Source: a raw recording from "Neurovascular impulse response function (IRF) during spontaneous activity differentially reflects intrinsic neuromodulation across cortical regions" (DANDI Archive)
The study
The authors image the dorsal cortex of awake, head-fixed mice through a wide-field microscope during spontaneous activity, recording neuronal calcium, a neuromodulator (norepinephrine or acetylcholine) and hemoglobin together, with pupil, whisking and body movement. They ask whether the coupling between neuronal activity and blood vessels depends on neuromodulation and arousal, and how it differs across regions.

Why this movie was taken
It is one of many such recordings, not chosen for its content; no stimulus. Female Thy1-jRGECO1a mouse with the GRAB-ACh sensor. One of two imaged hemispheres, front up, midline at right. Four panels of the same field, brighter meaning more, left to right: calcium (jRGECO1a, -6.0 to +6.4% dF/F), acetylcholine (-3.2 to +4.3% dF/F), total hemoglobin (blood volume, ±3.4 µM), deoxyhemoglobin (-6.9 to +5.5 µM). 0 to 37.4 s, 188 frames, two 10 Hz frames averaged per frame. Pupil (run median 0.24): 0.18-0.22 until 15 s, 0.25 at 15-16.5 s, peak 0.30 at 25.5-27 s. Whisking is higher at 4.5-6, 12-19.5 and 22.5-25.5 s. Single cells are not resolved; vessel outlines or dimming in panels 1-2 can be artefacts. Smoothed change-from-baseline data, masked black outside the brain; motion and bleaching not further corrected; spatial scale not recorded.

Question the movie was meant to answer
How do calcium, acetylcholine and hemoglobin vary over space and time, and how do they relate to each other and to pupil and whisking?

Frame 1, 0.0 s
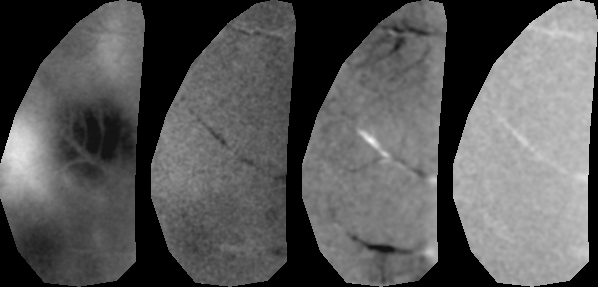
The dorsal cortex of an awake mouse couples three systems here. Thy1-jRGECO1a reports pooled calcium in excitatory neurons, mainly pyramidal cells, including their superficial dendrites and axons. GRAB-ACh reports acetylcholine at the cell surface, released in cortex largely by basal forebrain axons. Hemoglobin reports the vessels those cells influence. In other work, active neurons and their neighbours dilate arterioles within about a second or two, so blood volume rises and the extra oxygenated flow washes out deoxyhemoglobin. Acetylcholine rises with arousal and may alter that coupling. With no stimulus, the recording asks how these signals covary with pupil and whisking.

At the start the pupil is small, below the run median, so arousal is probably low, and cortical acetylcholine is accordingly slightly below baseline and nearly uniform. Neuronal activity is nonetheless strongly regional: calcium is high in lateral cortex, probably lateral somatosensory areas, and deeply reduced in a medial patch, probably limb or trunk sensorimotor cortex. Surface vessels cross that patch as paler branches because they carry little indicator. Neither hemoglobin map mirrors this pattern: blood volume is slightly below baseline, most in frontal cortex, and deoxyhemoglobin is about 1 µM above it almost everywhere. The vessels are therefore already in a mildly low-inflow state set before this activity, and any response to it has not yet developed, or is weak.

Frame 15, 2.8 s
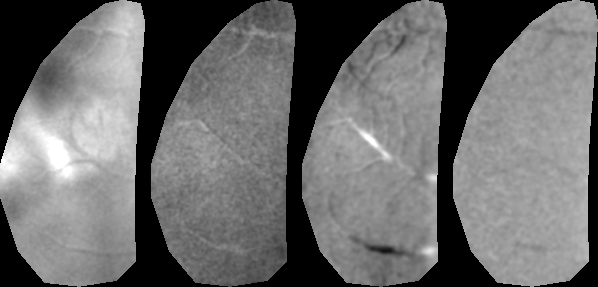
Excitatory neurons switch regions several times within the interval. The lateral calcium activity peaks near 0.4 s and collapses by 1.0-1.4 s; the medial sensorimotor patch recovers to about baseline at 0.8 s, then is deeply suppressed by 1.4-1.8 s. At 2.0 s an arc from anterolateral to lateral cortex activates strongly while posterior cortex falls silent, and by 2.4 s the anterolateral part is itself suppressed. Lateral cortex reactivates at 2.6 s and most of the cortex joins by 2.8 s, strongest in a lateral band, probably somatosensory, and in the medial patch; an anterolateral area stays low. Such abrupt alternation, with a small pupil, suggests quiet-state network fluctuations.

Blood volume rises broadly and abruptly at 1.0 s, peaks at 1.4-1.8 s and is nearly back by 2.8 s. Deoxyhemoglobin climbs to about 2.4 µM at 1.0 s, then falls to baseline by 2.0 s, including in the oblique surface vessel, as expected if inflow washes it out. The delay fits a response to the lateral burst, but the breadth also fits hemisphere-wide vascular control. The new activation is too recent for its response to show.

Acetylcholine dips around 1.4-1.8 s, most frontally, then recovers; because blood volume peaks then, residual hemoglobin absorption may contribute.

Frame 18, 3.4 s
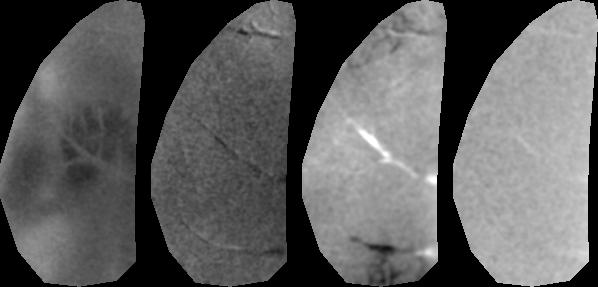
Excitatory neurons end their shared activation almost together. The bright lateral, probably somatosensory, band fades by 3.0 s and is nearly gone by 3.2 s, and by 3.4 s the medial sensorimotor patch is again deeply suppressed, with surface vessels paler across it. The anterolateral area, low at 2.8 s, is now relatively active. A return to the same pattern suggests a recurring network state, probably a synchronous drop in firing after an active period; indicator decay means firing likely fell earlier than calcium.

Acetylcholine rises briefly in anteromedial, probably frontal motor, cortex at 3.0-3.2 s, then falls broadly. Regional cholinergic release could explain the rise, though paired light-dark vessel edges there indicate some movement.

Blood volume climbs modestly across much of the cortex by 3.4 s, roughly when a response to the activation would begin. Deoxyhemoglobin also edges up rather than falling, so washout is not yet evident; it may still be rebounding from the earlier inflow.

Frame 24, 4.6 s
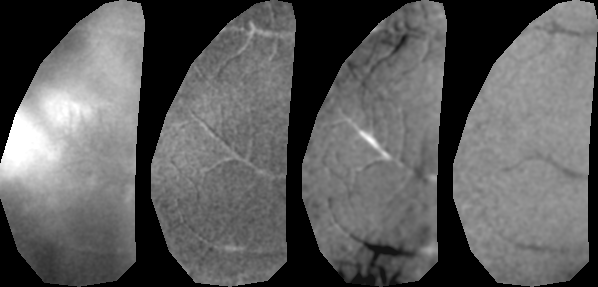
Excitatory neurons pass from deep suppression into a strong, widespread activation as whisking begins (from about 4.5 s). Suppression first spreads anterolaterally from the medial sensorimotor patch at 4.0-4.2 s. Posterior cortex then activates at 4.4 s, and by 4.6 s lateral cortex, probably whisker somatosensory, exceeds the display range, with a second focus where suppression had just been. Whisker reafference and arousal-linked input could both drive this; a rebound from the silent state may add to it. The posterior lead argues against whisker input alone, and posterior activity is already weaker by 4.6 s.

Acetylcholine is lowest near 4.0 s and rises broadly by 4.6 s, consistent with cholinergic release near whisking onset, although falling hemoglobin absorption may inflate it.

Blood volume peaks at 3.6-3.8 s, then declines, while deoxyhemoglobin falls, especially in surface vessels that are probably veins. This now supports delayed washout after the 2.4-2.8 s activation. The sharper volume drop at 4.6 s is too early to be a response to the new burst, and crisp vessel edges suggest movement contributes.

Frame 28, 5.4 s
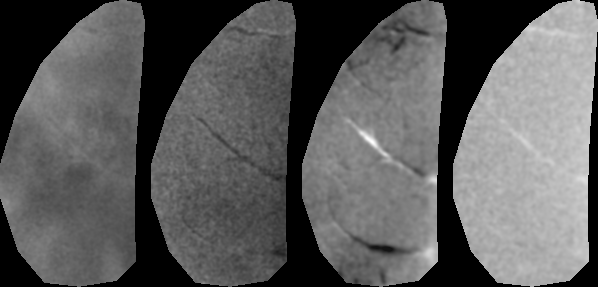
Excitatory neurons turn the lateral burst into a short activation that shifts backward and toward the midline, then end it, although whisking stays raised until about 6 s. By 4.8 s the lateral, probably whisker somatosensory, cortex has fallen sharply while posterior and midline areas, probably visual and retrosplenial, activate. The posteromedial part lingers at 5.0 s; by 5.2-5.4 s calcium is low and fairly even, with a small central patch lowest. This suggests a transient tied to whisking onset or a spreading network event, rather than activity sustained by whisking.

Acetylcholine climbs to 4.8 s, highest in anteromedial, probably frontal motor, cortex, then falls abruptly by 5.0 s. Focal release could explain the peak, but deoxyhemoglobin steps up as the signal drops, and the oblique vessel darkens in the sensor map as it brightens in deoxyhemoglobin, so absorption probably contributes.

Blood volume partly recovers. The near-uniform deoxyhemoglobin rise does not follow the calcium pattern, so fading washout or movement is likelier than local oxygen use; no washout from this burst is visible yet.

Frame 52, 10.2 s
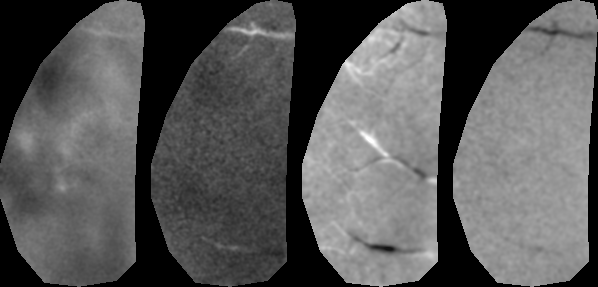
Excitatory neurons move through a succession of regional activations while whisking is low after about 6 s and the pupil stays small, so this looks like internally generated network activity. Anterolateral cortex is active through most of 6.8-8.4 s, joined at 7.8 s by a band, probably along somatosensory cortex, between suppressed patches. A brief, very strong burst in far lateral cortex follows at 9.2 s, continues with frontal motor cortex at 9.4 s, and gives way by 9.8 s to deep silence in lateral and posterior cortex.

The vessels first enter a low-inflow phase. After a dip to just below baseline at 6.2-6.8 s, deoxyhemoglobin climbs everywhere to about 2.5 µM at 8.2-8.6 s while blood volume stays low from 7.0 s, as reduced inflow with continuing oxygen use would produce. Refilling starts in the active region: from about 7.6 s anterolateral vessels, probably pial arteries, and nearby tissue gain about 1 µM more blood than the rest, roughly 0.8 s after local activity rose. This is local coupling that the uniform deoxyhemoglobin map hides. Volume then rises broadly by 9.4-10.0 s and deoxyhemoglobin washes out to baseline by 10.2 s, with vasomotion possibly contributing.

Acetylcholine declines most in frontal motor cortex, lowest at 8.4-9.0 s, consistent with low arousal; its frontal bias exceeds the nearly uniform deoxyhemoglobin rise. Frontal levels then partly recover, and the whole map is low at 9.8 s with the neuronal silence.

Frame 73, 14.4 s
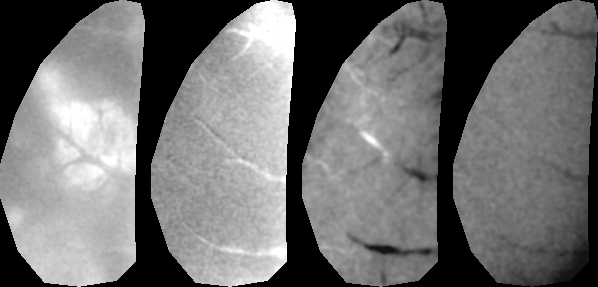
Excitatory neurons in the medial sensorimotor patch, so often suppressed earlier, become the most active cortex by 14.4 s, exceeding the display range while most other areas rise moderately. The patch first stirs briefly at 10.4 s, and it stands above a deeply silent posterior cortex at 10.6 s; posterior cortex rebounds at 10.8 s, activity shifts to lateral areas (11.4-12.4 s), and the patch stays below baseline until 13.6 s. Its burst starts at 14.2 s together with anterolateral cortex. Whisking has been raised since 12 s, so it alone does not explain the burst; limb or trunk movement, probably represented here, is a plausible trigger.

Acetylcholine rises in frontal motor cortex at 10.4-11.0 s, then returns there repeatedly from about 11.8 s and builds to 13.4 s before rising everywhere by 14.4 s. This suggests cholinergic release with growing arousal, starting frontally and preceding both the burst and the pupil increase at 15 s. In other work cholinergic axons across the dorsal cortex become active at whisking onset [PMC10238096].

Blood volume falls gradually and deoxyhemoglobin recovers by 12.2 s, so the earlier inflow fades. Deoxyhemoglobin then drops by 2 µM in a single step at 14.2 s, most near the posterior midline, as frontal blood volume also falls: this is too early for washout after the burst, so movement may contribute, and reduced absorption may inflate the acetylcholine signal.

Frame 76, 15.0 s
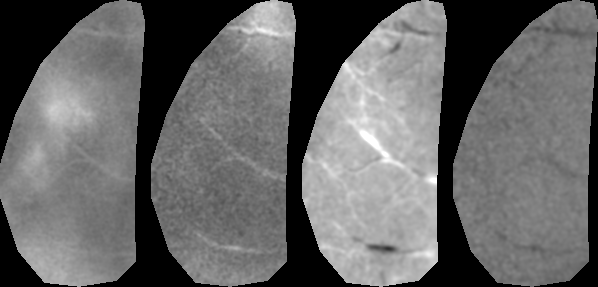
Excitatory neurons end the medial sensorimotor burst abruptly: calcium there is only slightly raised by 14.6 s, while posterior, probably visual, cortex stays relatively active to 14.8 s. By 15.0 s two lateral foci appear, probably in somatosensory cortex, and the medial patch is relatively low. Whisking remains raised throughout, so it may drive the lateral foci but cannot alone explain the switch. The first drop is fast for jRGECO1a decay, so movement may have exaggerated the 14.4 s peak.

Blood volume then rises broadly, mostly after 14.6 s, and fine branches reaching in from the lateral edge, probably pial arteries, stand out. The delay suits early dilation after the burst, but the breadth also suits arousal-linked vasomotion. Parenchymal deoxyhemoglobin barely changes, so washout is not yet evident.

Acetylcholine falls nearly everywhere, persisting most in frontal motor cortex, even as the pupil widens. Rising blood absorption probably deepens this drop, so it need not mean that release stopped.

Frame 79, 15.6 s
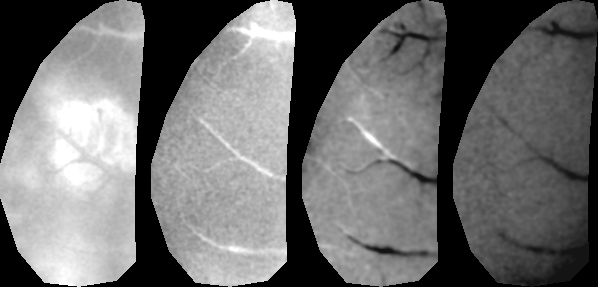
Excitatory neurons recruit the medial sensorimotor patch again, about 1.2 s after its 14.4 s burst. Activity extends medially from the lateral foci at 15.2 s, breaks out in patches within and beside the sensorimotor area at 15.4 s, then exceeds the display range there at 15.6 s as the rest of the cortex rises moderately. The stepwise recruitment and regional shape argue for real activation, probably related to limb or trunk movement during continued whisking.

Acetylcholine stays raised in frontal motor cortex and rises everywhere by 15.6 s, consistent with cholinergic release while the pupil is wider.

Blood volume, still high at 15.2 s, falls broadly by 15.6 s, while deoxyhemoglobin drops, most clearly in large vessels that are probably veins. Washout from the 14.4 s burst may contribute, but the new burst is too recent to have caused it. The same abrupt combination accompanied the 14.4 s burst, so movement probably contributes, and lower hemoglobin absorption may inflate the acetylcholine rise, especially along vessels.

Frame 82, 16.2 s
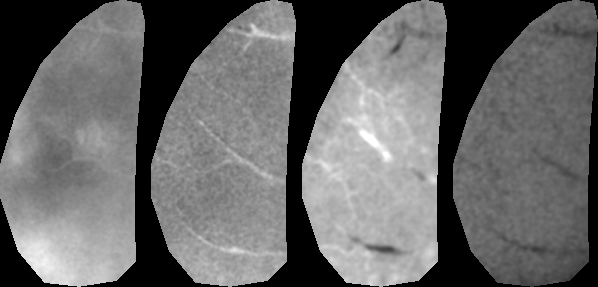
Excitatory neurons end the second medial sensorimotor burst within about 0.4 s, as they did the first, while whisking stays raised. Calcium there is already fading at 15.8 s, when lateral cortex remains active, and by 16.2 s a zone beside and behind the patch is suppressed. Only a small anteromedial remnant persists, and activity is now strongest posterolaterally, probably in visual cortex. This repeated burst followed by low activity suggests brief movement-linked events or recruitment followed by inhibition, though movement may exaggerate the rapid drop.

Acetylcholine peaks at 15.8 s, slightly after calcium, then falls broadly although the pupil stays wider; frontal motor cortex holds it longest.

Blood volume climbs from 16.0 s, with branching vessels around the sensorimotor area, probably pial arteries, standing out. Parenchymal deoxyhemoglobin stays below baseline despite a slight recovery, so the added blood is probably oxygenated inflow. Delayed dilation after the 14.4 s burst, early dilation after this one and arousal-linked vasomotion could overlap. The added absorption probably deepens the acetylcholine fall.

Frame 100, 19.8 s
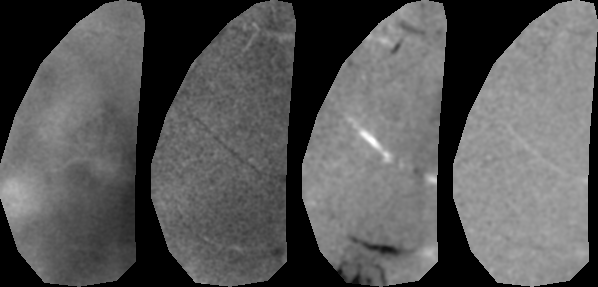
Excitatory neurons produce a third widespread burst by 16.8 s, again about 1.2 s after the last, strongest anterolaterally and in the medial sensorimotor area. No comparable burst follows, although whisking stays raised until 19.5 s. Instead, posterior and retrosplenial cortex fall deeply silent for a moment at 17.6 s, activity appears in lateral and posterolateral cortex by 18.0 s, is weak by 19.2 s, and returns in a lateral focus by 19.8 s as posteromedial, probably retrosplenial and visual, cortex falls low. The spacing suggests a brief series of movements or network cycles, not a steady whisking drive.

Acetylcholine peaks with this burst in frontal motor cortex, drops by 17.4 s, and is below baseline nearly everywhere by 19.8 s, so release probably wanes. Rising deoxyhemoglobin may exaggerate the fall, since the oblique vessel turns from light to dark in the sensor map.

Blood volume dips at 16.8 s, partly recovers, and nears baseline by 19.8 s. Deoxyhemoglobin rises from almost 3 µM below baseline to baseline by 18.0 s and stays there: oxygenated inflow is fading, with no clear delayed washout after this third burst.

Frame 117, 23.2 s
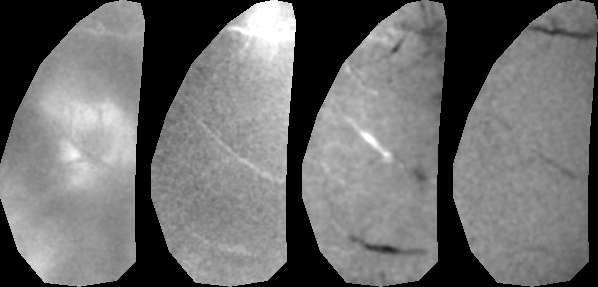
Excitatory neurons return to the medial sensorimotor area in a fourth burst, now during the whisking that begins around 22.5 s. Before it, posterior and retrosplenial cortex drop into a deep silence at 20.8 s that is over by 21.0 s, when far lateral cortex is active; a weaker anterolateral focus follows at 21.6 s, while a small central zone stays low. The medial patch is suppressed at 22.6 s, yet by 23.2 s it and the central zone are strongly active. Limb or trunk movement accompanying whisking, or rebound from the low state, could recruit them.

Acetylcholine is already high in frontal motor cortex from 22.4 s, before this burst, then doubles there by 23.2 s and rises more weakly elsewhere. This supports frontally biased cholinergic release with arousal. Its extent exceeds the vessels, although lower hemoglobin absorption may inflate it by 23.2 s.

Blood volume rises slightly by 22.4-22.8 s, with fine lateral vessels, probably pial arteries, standing out; this fits weak dilation after the 21.0-21.6 s activity. Deoxyhemoglobin climbs to about 1 µM at 21.6 s and falls after 22.0 s, so this washout cannot be a response to the new burst. Volume dips slightly as the burst appears.

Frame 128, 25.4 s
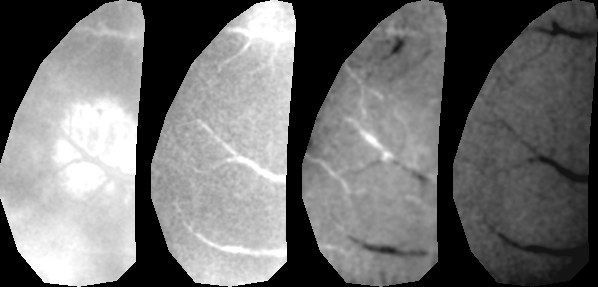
Excitatory neurons now hold the medial sensorimotor area active instead of ending the burst within half a second. After peaking at 23.4 s its calcium stays above about 3% for more than 2 s, fluctuating rapidly with further peaks at 24.2, 24.6 and 25.4 s; at the last it exceeds the display range as posterior and posterolateral cortex also rise. Sustained or repeated body movement during this whisking could drive it.

The vessels give the clearest dilation-and-washout sequence so far. Branching vessels, probably pial arteries, gain blood from 24.0 s, 0.6-0.8 s after the burst, and peak across the hemisphere at 24.4-24.6 s, least in frontal cortex. Deoxyhemoglobin falls everywhere to almost 5 µM below baseline, and probable draining veins reach their lowest levels around 25.0 s. Timing fits the burst, but the breadth suggests arousal-linked dilation adds to local coupling. Volume is back near baseline by 25.4 s although neurons are still active, perhaps partly through movement, while deoxyhemoglobin stays low.

Acetylcholine eases frontally until 24.0-24.4 s, then rises broadly toward the pupil peak. Release probably contributes, but the bright veins match deoxyhemoglobin loss, so reduced absorption may inflate it.

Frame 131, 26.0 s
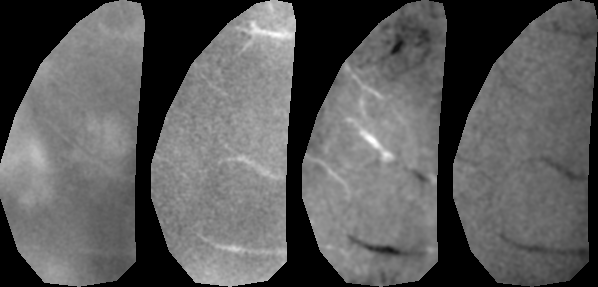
Excitatory neurons end the sustained medial sensorimotor activation within about 0.6 s, as whisking subsides after 25.5 s. Its patches weaken at 25.6 s, break into remnants by 25.8 s as a small far-posterior, probably visual, focus briefly outlasts its surroundings, and are barely raised by 26.0 s. Activity then remains mainly in lateral, probably whisker somatosensory, cortex, while posteromedial, probably retrosplenial and visual, cortex drops below baseline. Lost movement-related drive or recruited inhibition could end it; jRGECO1a decay makes the true stop earlier.

Acetylcholine reaches its highest hemisphere-wide level at 25.6 s, just after the calcium peak, then falls within 0.4 s although the pupil is at its peak. Frontal motor cortex loses its strong excess, a regional drop that the nearly uniform deoxyhemoglobin rise cannot fully explain, so release there probably wanes. Pupil size therefore does not track this signal moment by moment.

Deoxyhemoglobin recovers part way, including in probable veins, while blood volume changes little apart from a slight frontal decrease. This suggests fading washout; oxygen use confined to the active patch would be less uniform. No new dilation is evident.

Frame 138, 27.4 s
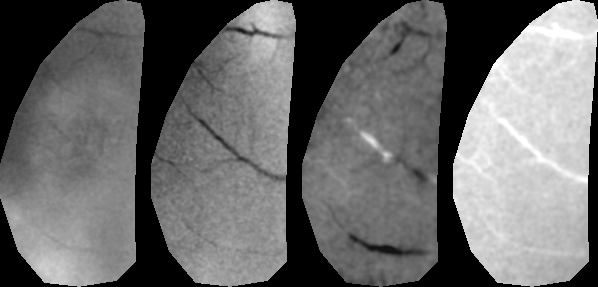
Vessels swing from washout to excess deoxyhemoglobin as the earlier dilation ends. Blood volume falls across the hemisphere from 26.2 to 27.2 s, most deeply in frontal cortex, while deoxyhemoglobin passes baseline around 26.8 s and is more than 3 µM above it by 27.4 s, strongest in probable draining veins. Reduced inflow after constriction, with continuing oxygen use, could explain both; noradrenergic constriction is possible but not measured here. The last step, when volume partly recovers, may include movement.

Excitatory neurons do not share this uniform pattern. Activity persists in lateral, probably whisker somatosensory, cortex to 26.6 s, then shifts backward as a band at 26.8-27.0 s and reaches the posterolateral edge by 27.4 s, while a central zone stays low. With whisking reduced, this resembles internally propagated activity.

Acetylcholine eases to about baseline by 27.0 s, then rises in frontal motor cortex by nearly 2% at 27.2-27.4 s. Blood volume barely changes at that step and the deoxyhemoglobin increase is almost uniform, so renewed regional release is likely; the dark vessels in the sensor map are absorption.

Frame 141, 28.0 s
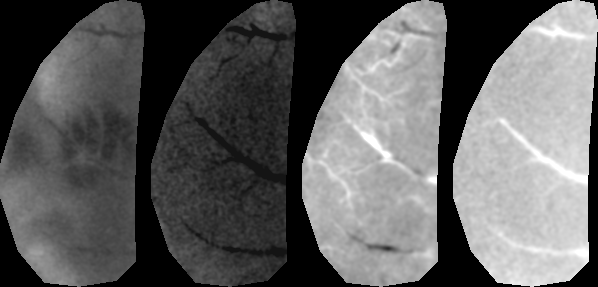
Vessels refill from the low-inflow state: branching vessels entering from the lateral edge, probably pial arteries, gain blood by 27.8 s, and volume is raised across the hemisphere by 28.0 s. Deoxyhemoglobin peaks at 27.6 s, then recedes while still well above baseline. Volume rising as deoxyhemoglobin falls means oxygenated blood is arriving, so washout is beginning. Dilation after the 26.8-27.4 s activity could contribute, but its breadth, including over suppressed cortex, favours a global rebound or vasomotion.

Excitatory neurons in the medial sensorimotor patch meanwhile fall silent together: calcium drops at 27.6 s, is lowest at 27.8 s and slightly recovers by 28.0 s, as activity fades posterolaterally and emerges in an anterolateral focus. This repeats the earlier quiet-state pattern, although whisking remains modest rather than absent.

Acetylcholine loses its frontal excess after 27.6 s and is low everywhere by 28.0 s. The regional loss suggests waning release, but rising blood absorption probably deepens the fall, especially along veins.

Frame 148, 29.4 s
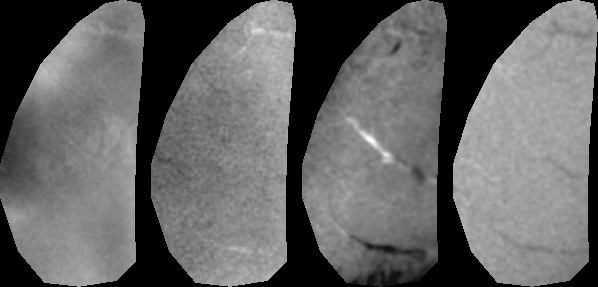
Vessels complete the refill, then return to baseline. The probable pial arteries and the whole hemisphere reach peak blood volume at 28.2-28.4 s, while deoxyhemoglobin falls to slightly below baseline by 28.6-28.8 s. This confirms washout of the earlier excess. Volume then declines, with a sharp last drop by 29.4 s, and deoxyhemoglobin drifts back up by about 1 µM by 29.2 s as inflow fades; it does not change with the last volume step, and ragged posterior dark streaks suggest movement contributes there.

Excitatory neurons shift their quiet zone rather than waking uniformly. Suppression leaves the medial sensorimotor patch after 28.6 s, deepens anterolaterally by 29.0 s, and by 29.4 s is confined to far lateral cortex. An anterolateral focus activates at 29.2 s where neurons had just been silent, which suggests rebound or a travelling network state. The vascular changes do not follow this pattern, favouring global control.

Acetylcholine recovers slowly, then rises abruptly by 29.4 s, most in frontal motor and midline cortex. Falling blood absorption probably inflates the step, but its regional bias suggests renewed release, without a noted whisking increase.

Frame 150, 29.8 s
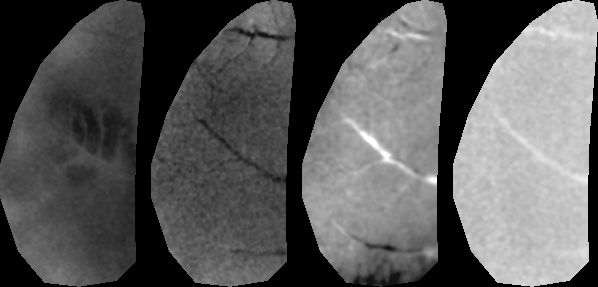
Excitatory neurons in the medial sensorimotor area fall silent again within about 0.4 s. Calcium first drops in anterior and central cortex at 29.6 s, while posterolateral, probably visual, cortex stays active. By 29.8 s the medial patch and a small zone behind it are deeply suppressed, with surface vessels paler across them, and posteromedial cortex is low too. Far lateral cortex, suppressed at 29.4 s, is now relatively spared, so the quiet zone has shifted medially. This recurrence of the 27.8 s pattern, about 2 s later, suggests a returning network silent state.

Blood volume and deoxyhemoglobin rise together, with deoxyhemoglobin clearest in probable veins, so this is not washout. Venous filling or waning oxygenated inflow could contribute, but so abrupt a reversal supports movement in the 29.4 s step.

Acetylcholine falls broadly, with a slight frontal excess remaining. Release may wane, but rising absorption must deepen the loss, most clearly along the dark veins.

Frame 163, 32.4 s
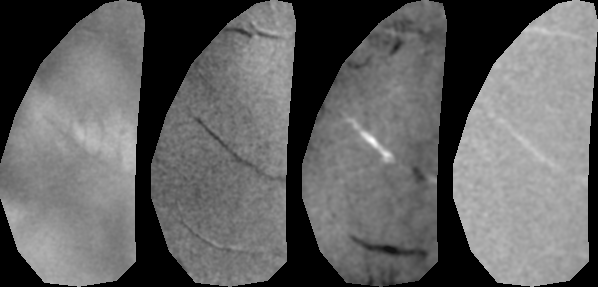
Vessels complete another dilation-and-washout cycle. Blood volume keeps rising to a broad peak at 30.0-30.8 s, while deoxyhemoglobin falls until about 31.2 s, when probable veins are lowest, then rises through baseline at about 31.7 s to almost 1 µM above it by 32.0 s as volume declines below baseline. The continued volume rise suggests that the 29.8 s increase was largely early filling, not just recovery from a movement step. Because filling includes silent cortex, global vascular control probably adds to any response to earlier activity.

Excitatory neurons pass the quiet state backward: the medial patch partly recovers as anterolateral and then posterolateral, probably visual, cortex fall deeply silent at 30.4-30.6 s. Posterior cortex is back at about baseline by 31.6-31.8 s, suggesting release or rebound. Lateral and medial sensorimotor foci follow at 32.0-32.2 s, and by 32.4 s activation is widespread, while whisking is only modest.

Acetylcholine stays low, frontally at 32.0 s too, then rises there by 32.4 s. The regional bias suggests release, though the accompanying volume drop may inflate it or reflect movement; inverted veins in the sensor map indicate absorption.

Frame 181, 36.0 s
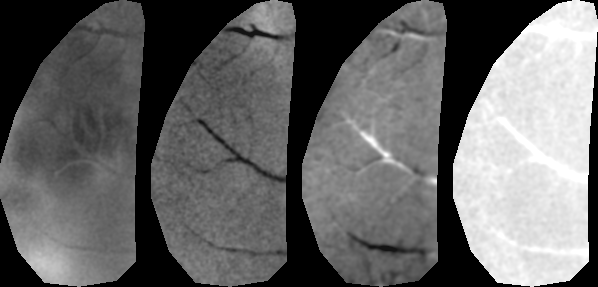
Vessels repeat the earlier 24-27.6 s cycle from dilation through washout to excess deoxyhemoglobin, but with a smaller dilation. Blood volume jumps by about 1 µM across the hemisphere by 33.0 s, with fine branches that are probably pial arteries standing out, and deoxyhemoglobin is about 3 µM below baseline at 33.6-34.2 s; both changes are clearly weaker than before. Volume then falls to its lowest level at 35.6 s, and deoxyhemoglobin climbs to about 4.3 µM by 36.0 s, nearly matching the earlier overshoot. Reduced inflow with continuing oxygen use would explain this near-uniform excess, and because it follows a weaker dilation, active constriction is likelier than passive undershoot.

Excitatory neurons burst in the medial sensorimotor area at 33.4-33.6 s, with posterior cortex, as pupil and whisking rise modestly. Volume had risen already, so the 32.4 s activation is the likelier neuronal trigger. Activity then moves anterolaterally and laterally, returns weakly over much of the cortex at 35.6 s, and by 36.0 s persists posterolaterally while the patch is silent.

Acetylcholine peaks frontally with both the 33.6 and 35.6 s activations. The second peak comes as deoxyhemoglobin is rising, so falling deoxyhemoglobin cannot produce it, though the volume minimum may inflate it. Absorption darkens the veins at 36.0 s and probably deepens the later decline.

